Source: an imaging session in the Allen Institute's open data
# A motor cortex neuron that earned water with or without its bursts

For sixteen minutes, one neuron in the motor cortex of a mouse controlled a water port. The port reached the mouse on 76 of 79 trials, which looks like mastery. Yet the neuron was most active at the wrong time, about two seconds after the water had come. It never became more active while the port was travelling, and in the last five minutes it lost two thirds of its bursts. The experimenter's note on the session reads "no learning".

One likely reason is that the port hardly needed the cell's bursts: noise in its resting fluorescence was usually enough to bring the water. The session therefore shows superficial motor cortex when reward is nearly free. Under that condition the main activity came from a scattered group of cells that switched on and off together, probably with the animal's own movements. A second, smaller group fired strongly just four times.

## The circuit and the experiment

Layer 2/3 of motor cortex receives input from somatosensory cortex and thalamus (Goz and Hooks, 2023) and feeds the deeper layers that send commands out of the cortex. A brain–computer interface lets an experimenter choose which of its cells matters for reward. In published work with this task, mice raised the activity of that "conditioned neuron" about 2.2-fold within 40 trials, while most other cells changed little. Brief bursts of the cell produced most of the port's movement in the last second before reward (Daie and colleagues, 2026, preprint).

Here, 379 neurons were imaged 58 times a second, 120 µm deep in the primary motor cortex of a head-fixed, four-month-old male. Activity is given as ΔF/F, the fractional rise of a cell's calcium fluorescence above rest, so that 1 means a doubling. The mouse carried the gene-editing enzyme Cas9. The records do not say what was injected into its cortex, so neither the cell types nor any edited gene are known.

Each trial began with the port withdrawing, followed 0.18 s later by a tone. The port then stepped back toward the mouth whenever the conditioned neuron's fluorescence exceeded a threshold, faster for a brighter signal. If it arrived within 10 s, a lick released water. All measurements below come from this one session. Three brief attempts preceded the main run, and earlier training is unknown.

## The port usually arrived even without bursts

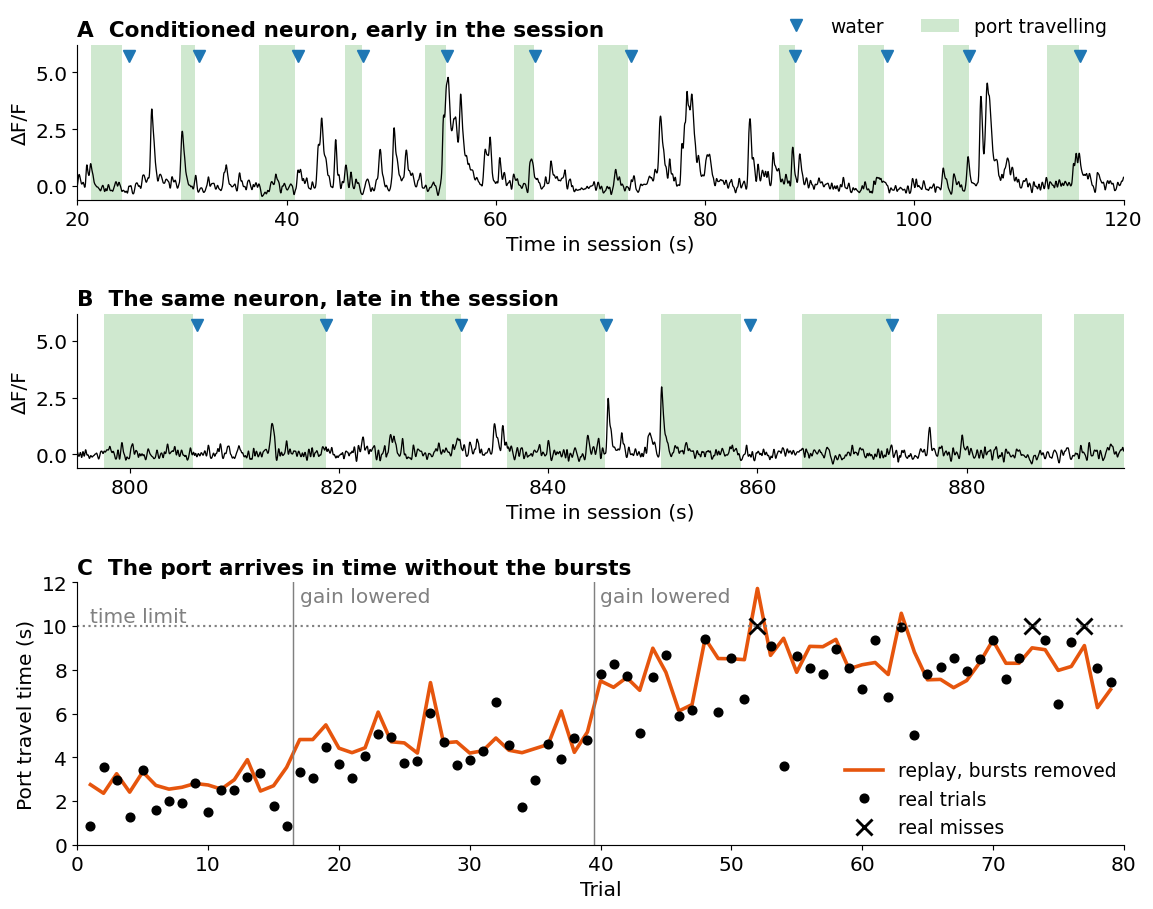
The conditioned neuron was among the most active cells in the field. It produced 188 bursts, meaning calcium peaks above 1 ΔF/F, with a median height of 1.9. But on 28 of the 76 successful trials it produced none between the tone and the port's arrival.

The threshold lay inside the noise of the resting signal. When the cell was quiet, 54% of its readings still exceeded it. Successive quiet readings were almost unrelated to each other (correlation 0.02), as expected of photon noise and unlike the slow decay of a calcium signal. Upward flickers moved the port and downward flickers did not move it back, so the port crept steadily forward.

A fitted model of the port, driven by the cell's recorded signal, reproduced the real travel times with a median error of 0.55 s. It was slightly generous, completing all 79 trials. With every burst replaced by the cell's own resting noise, it still completed about 76, and less generous versions completed 60 to 70. The bursts did count for something, since they shortened the modelled journey from 6.2 to 5.4 s on average. They changed when the water came more than whether it came.

The gain between fluorescence and port speed was lowered twice, by a factor of 3.2 in all. Median travel time rose from 2.3 to 4.1 to 8.1 s, the last step enlarged by a dimming of the resting signal. The neuron did not compensate by firing more.

Reinforcement requires an outcome that differs according to what a cell does. That difference was small here, which is the simplest explanation for the lack of learning. It remains an inference. Mice that did learn also had a threshold at their cell's median spontaneous fluorescence (Daie and colleagues, 2026), so a low threshold alone does not prevent learning.

## The conditioned neuron fired fastest after the water

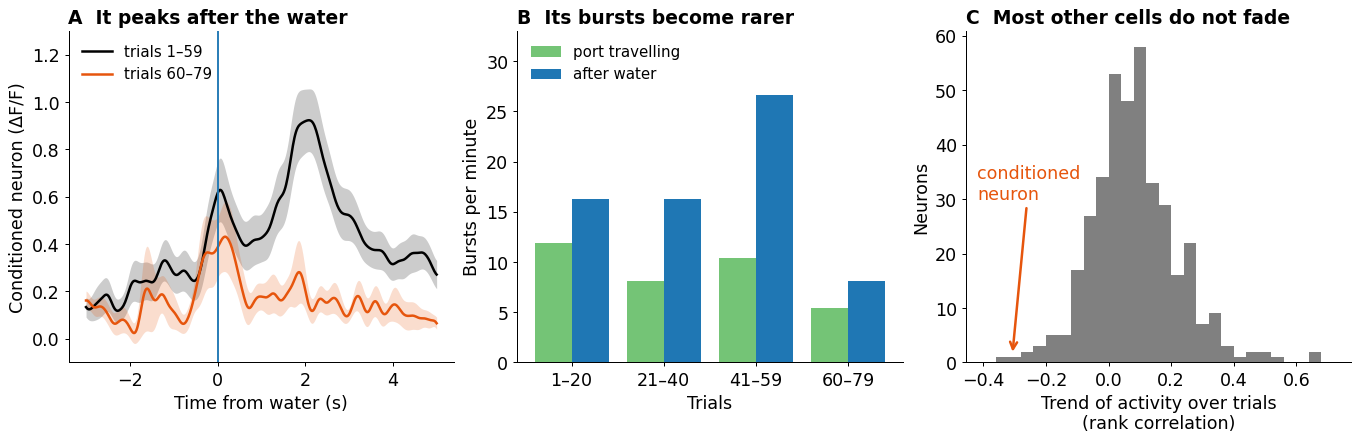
The cell had a clear place in the trial, but it was of little use for earning water. It burst 8.4 times a minute while the port was travelling and 17.6 times a minute in the 3.5 s after water, a window that held two fifths of its bursts. None of 5,000 random time shifts of its bursts gave so large a ratio. Its average activity peaked 1.8 s after the water. In the model, the cell's real timing brought the port in no sooner than the same activity shifted to random nearby moments (5.4 against 5.1 s).

The cell also gave a brief response at trial start, with a burst on 17 of 78 trials, and a smaller peak around the moment of reward. That smaller peak is no evidence of intent. A burst speeds the port, so chance bursts tend to be followed by arrival and water.

The late peak did not simply mark the end of licking. It stayed near 2 s whether the first bout of licks lasted under a second or about twice as long. One guess is that the cell takes part in a movement that follows drinking, such as a shift of the paws or jaw. Whatever drove the peak, training did not move it into the period of travel.

## It then faded while most other cells did not

Over the first 40 trials, the period in which other mice learn, the cell's activity during port travel had no trend (rank correlation with trial number, −0.04). Later its bursts became rare. They fell from 14.3 a minute in the first 59 trials to 5.0 a minute in the last 20, a dividing line chosen after seeing the data. Bursts nearly halved during travel and fell more steeply outside it, although average activity during travel showed no reliable decline.

Across whole trials, the cell's downward trend (−0.31) was among the three most negative of all 379 neurons. The typical neuron drifted slightly upward (+0.08), as did the other cells that had been most active at the start (+0.14). The fall was therefore neither a general quieting of the cortex nor the usual fate of a cell picked for being active.

Optical drift is a real rival. The cell's resting brightness fell by a quarter over the session, and the focal plane shifted near the eleventh minute, shortly before the bursts thinned out. However, that shift dimmed the cell by only 6%, and its typical remaining burst was as tall relative to rest as before (2.0 against 1.9 ΔF/F), although the tallest were gone. The cell seems to have burst less often while staying in view.

The mouse was changing too. Licks in the two seconds after water fell from a median of 12 in the first 20 trials to 8 in the last 20. Trials with more licks had somewhat more late activity in the cell, even allowing for the passage of time (correlation 0.26). Waning thirst may have removed the behaviour that the cell accompanied. A more speculative possibility is that the cell was trained downward, because after each reward the next trial could not start until its signal dropped below threshold. This session cannot separate the two.

## The circuit began to answer the moving port before the tone

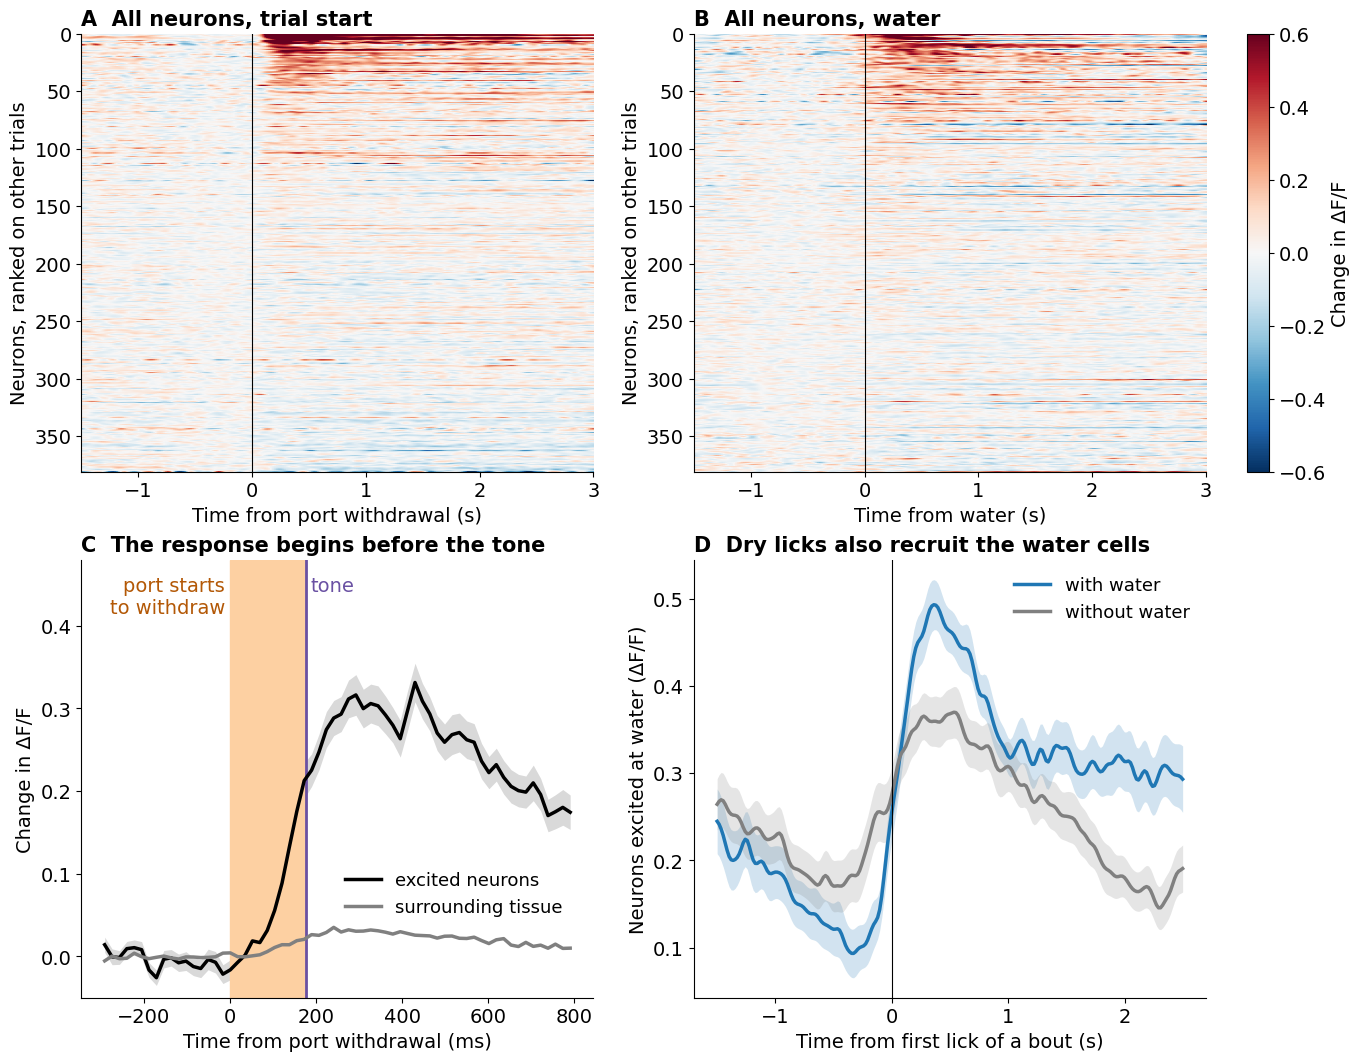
At trial start, 87 neurons (23%) were excited and 19 (5%) were suppressed, where randomly shifted timing yielded fewer than one responsive cell on average. The median excited cell rose by 0.19 ΔF/F. Together these cells responded on 74 of 78 trials, and as strongly in the last 20 trials as in the first 20.

This looks like a response to the go cue, but it began too early. The excited cells started to rise about 0.09 s after the port began to withdraw and reached half their peak at 0.15 s. When the tone sounded they stood at about 70% of it, and taken singly about half were past half their own peak. The tone cannot have started the response, although it may have added to the later part.

The response belonged to the cell bodies, as the surrounding tissue changed only about a tenth as much. It was undiminished on the 59 trials with no lick contact at the start. On the 12 trials with no detectable brain movement it was smaller but still present (0.20 against 0.27 ΔF/F over all trials).

The trigger was most likely the touch, sound or vibration of the retreating port. Somatosensory cortex and thalamus are known to excite the upper layers of whisker motor cortex directly (Goz and Hooks, 2023), and a similar route could carry this signal. But on average the brain began to shift just as the cells rose, so they may equally reflect a quick movement that the port provoked. For this circuit, the trial began when the port left.

## Cells active at reward followed the act of drinking

Around water delivery, 80 neurons (21%) were excited and 7 were suppressed. The excited cells began to rise about 0.1 s before the tongue touched the port and peaked about 0.4 s afterwards. Because water flowed only on contact, the first part of this response cannot have been caused by it.

On eight trials the mouse left the port waiting within reach for 3 to 12 s, and each time these cells rose when it finally licked. They also rose in bouts of licking that brought no water, by 0.16 ΔF/F against 0.30 with water. The dry bouts were shorter, with three licks in the first second against eight, so the difference need not reflect the value of the reward. These cells probably report licking and the body movements that go with it.

Thirty-two neurons were excited both at trial start and at water, where chance would give 18. That overlap points to something the two moments share.

## Fifty-five scattered cells rose and fell together

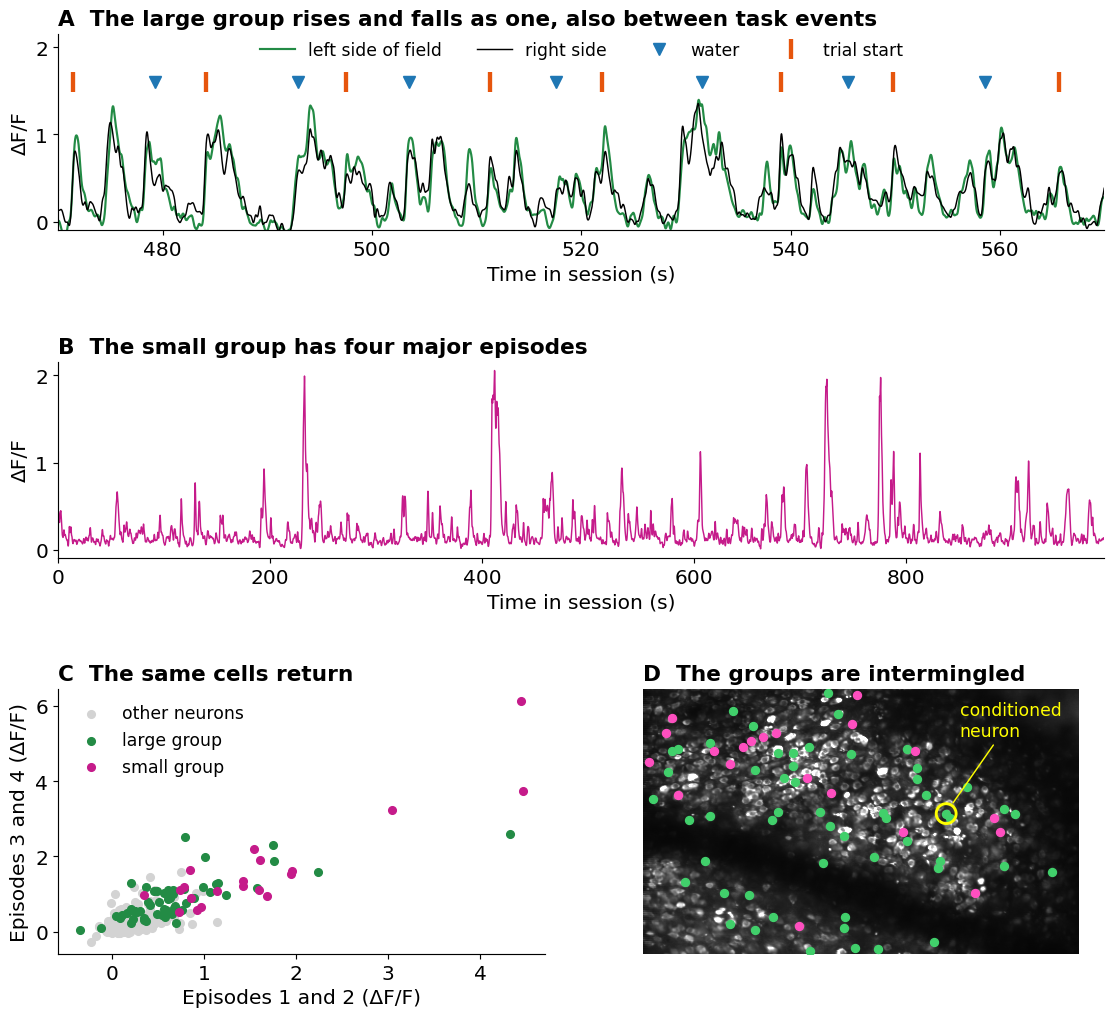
Most pairs of neurons were nearly independent, with a mean correlation of 0.02 that barely depended on distance. Against this background, 55 neurons (15%) formed a group whose members correlated at 0.23 on average. They were spread as widely as cells picked at random. Even so, the members on the left of the field and those on the right traced almost the same average time course, with a correlation of 0.88, against 0.44 for random cells. The group had no sharp edge, as about a third of the other neurons followed it weakly.

Fifty-two of the 55 were excited at trial start, at water or at both, so an average over trials would label them task cells. But they also rose together many times between those events. Task events and licks predicted only 13% of the variance in the group's activity in held-out stretches of the session. Tiny displacements of the brain, an indirect sign of body movement, predicted 30%. For a single member, the task predicted 5% of the variance, whereas other neurons, excluding close neighbours, predicted 33%.

The group did not depend on the task. In 45 s of spontaneous activity before the main run of trials, its two sides correlated at 0.94. Nor does it look like an artefact of the moving image. The two sides still correlated at 0.82 once task events and measured displacement were accounted for. Movement through the focal plane should also brighten some cells and dim others, whereas only one cell clearly moved against the group.

A widespread input related to movement or arousal, reaching some cells more strongly than others, would explain this pattern. Movement signals are known to be widespread in the mouse brain and stronger in motor-related regions (Wang, Kurgyis and colleagues, 2025). The conditioned neuron was a loose member of the group: 55% of its bursts fell in the quarter of the time when the group was most active. The group stayed just as active in the last 20 trials, but the conditioned neuron's activity at those moments fell from 0.82 to 0.32 ΔF/F. It had largely dropped out of a pattern that carried on without it.

## Twenty cells fired together in four rare episodes

A second group, of 20 neurons, was barely tied to the trial. Some members rose slightly at trial start, but task events predicted essentially none of their variance. The group had four major episodes, near minutes 4, 7, 12 and 13, and a dozen weaker, briefer ones. Each major episode lasted 3.4 to 8.5 s and lifted the group's mean to about 2 ΔF/F, from a usual level near 0.15, with three cells far outdoing the rest. All four began while the port was travelling, at no fixed delay from the tone.

The same cells returned each time. The 20 neurons most strongly recruited in the first two episodes, relative to their usual fluctuations, reached a median of 1.2 ΔF/F in the last two, more than five minutes later. During the twelve strongest other surges of the large group, they reached only 0.4. Nineteen of the 20 preferred the rare episodes. The large group was about equally active on both kinds of occasion, so the episodes added a particular set of cells on top of the common pattern.

Three of the four coincided with some of the largest sideways displacements of the brain in the session. On two of those trials the mouse left the port untouched for 8 and 11 s, against a usual delay of 0.2 s. Motion alone is an unlikely source of the signal. The surrounding tissue rose by no more than about 0.1 ΔF/F, and a cell's recruitment was unrelated to its sensitivity to a change of focus (correlation 0.01).

A plausible guess is that these cells belong to a specific, infrequent action, such as grooming or repositioning the body. No video was available to check. They show that a motor cortex neuron that barely follows a task can be strongly and repeatably engaged by something else.

## Half the cells showed no task response, and the others mostly kept their roles

Of the 379 neurons, 194 (51%) showed no reliable change at trial start, during early travel, before arrival, at water or after it. They were alive and as bright as the rest, producing a median of 1.2 clear calcium transients a minute against 2.0 in responsive cells. Their activity was largely their own. Other neurons predicted on average 3% of their variance, over half of which was measurement noise, compared with 17% for responsive cells. Some weak responses were surely missed, since the responsive fraction rose from 32% in the least active quarter of cells to 74% in the most active. Wholly silent neurons would not have been detected at all.

Strong preferences lasted. Of 46 neurons clearly excited at trial start in the first half of the session, 34 were reliably excited in the second. For water the count was 28 of 31. The pattern across all cells did shift somewhat. Early and late halves correlated at 0.63 for trial start and 0.53 for water, against 0.81 and 0.68 for randomly divided trials. Changing focus, longer trials and declining licking might each contribute to that drift, so it is not evidence of plasticity.

## What the session suggests

This patch of layer 2/3 had three overlapping kinds of activity: a widely shared signal, strong in about one cell in seven, a rare pattern in about one in twenty, and sparse, mostly independent firing in much of the remainder. Trial events engaged the shared signal but accounted for little of its course. Some 75 rewards did not move the conditioned neuron's firing into the period when it could earn them. The result fits the idea that reward reshapes a cortical neuron when its firing makes a real difference to the outcome, but does not test it. With so weak a link between firing and water, the session neither shows nor rules out a defect of learning in this mouse.

## Sources

Daie and colleagues (2026), Functional reorganization of motor cortex connectivity during learning, bioRxiv preprint, PMC12991118.

Goz and Hooks (2023), Correlated somatosensory input in parvalbumin/pyramidal cells in mouse motor cortex, eNeuro, PMC10167893.

Wang, Kurgyis and colleagues (2025), Brain-wide analysis reveals movement encoding structured across and within brain areas, Nature Neuroscience, PMC12779545.

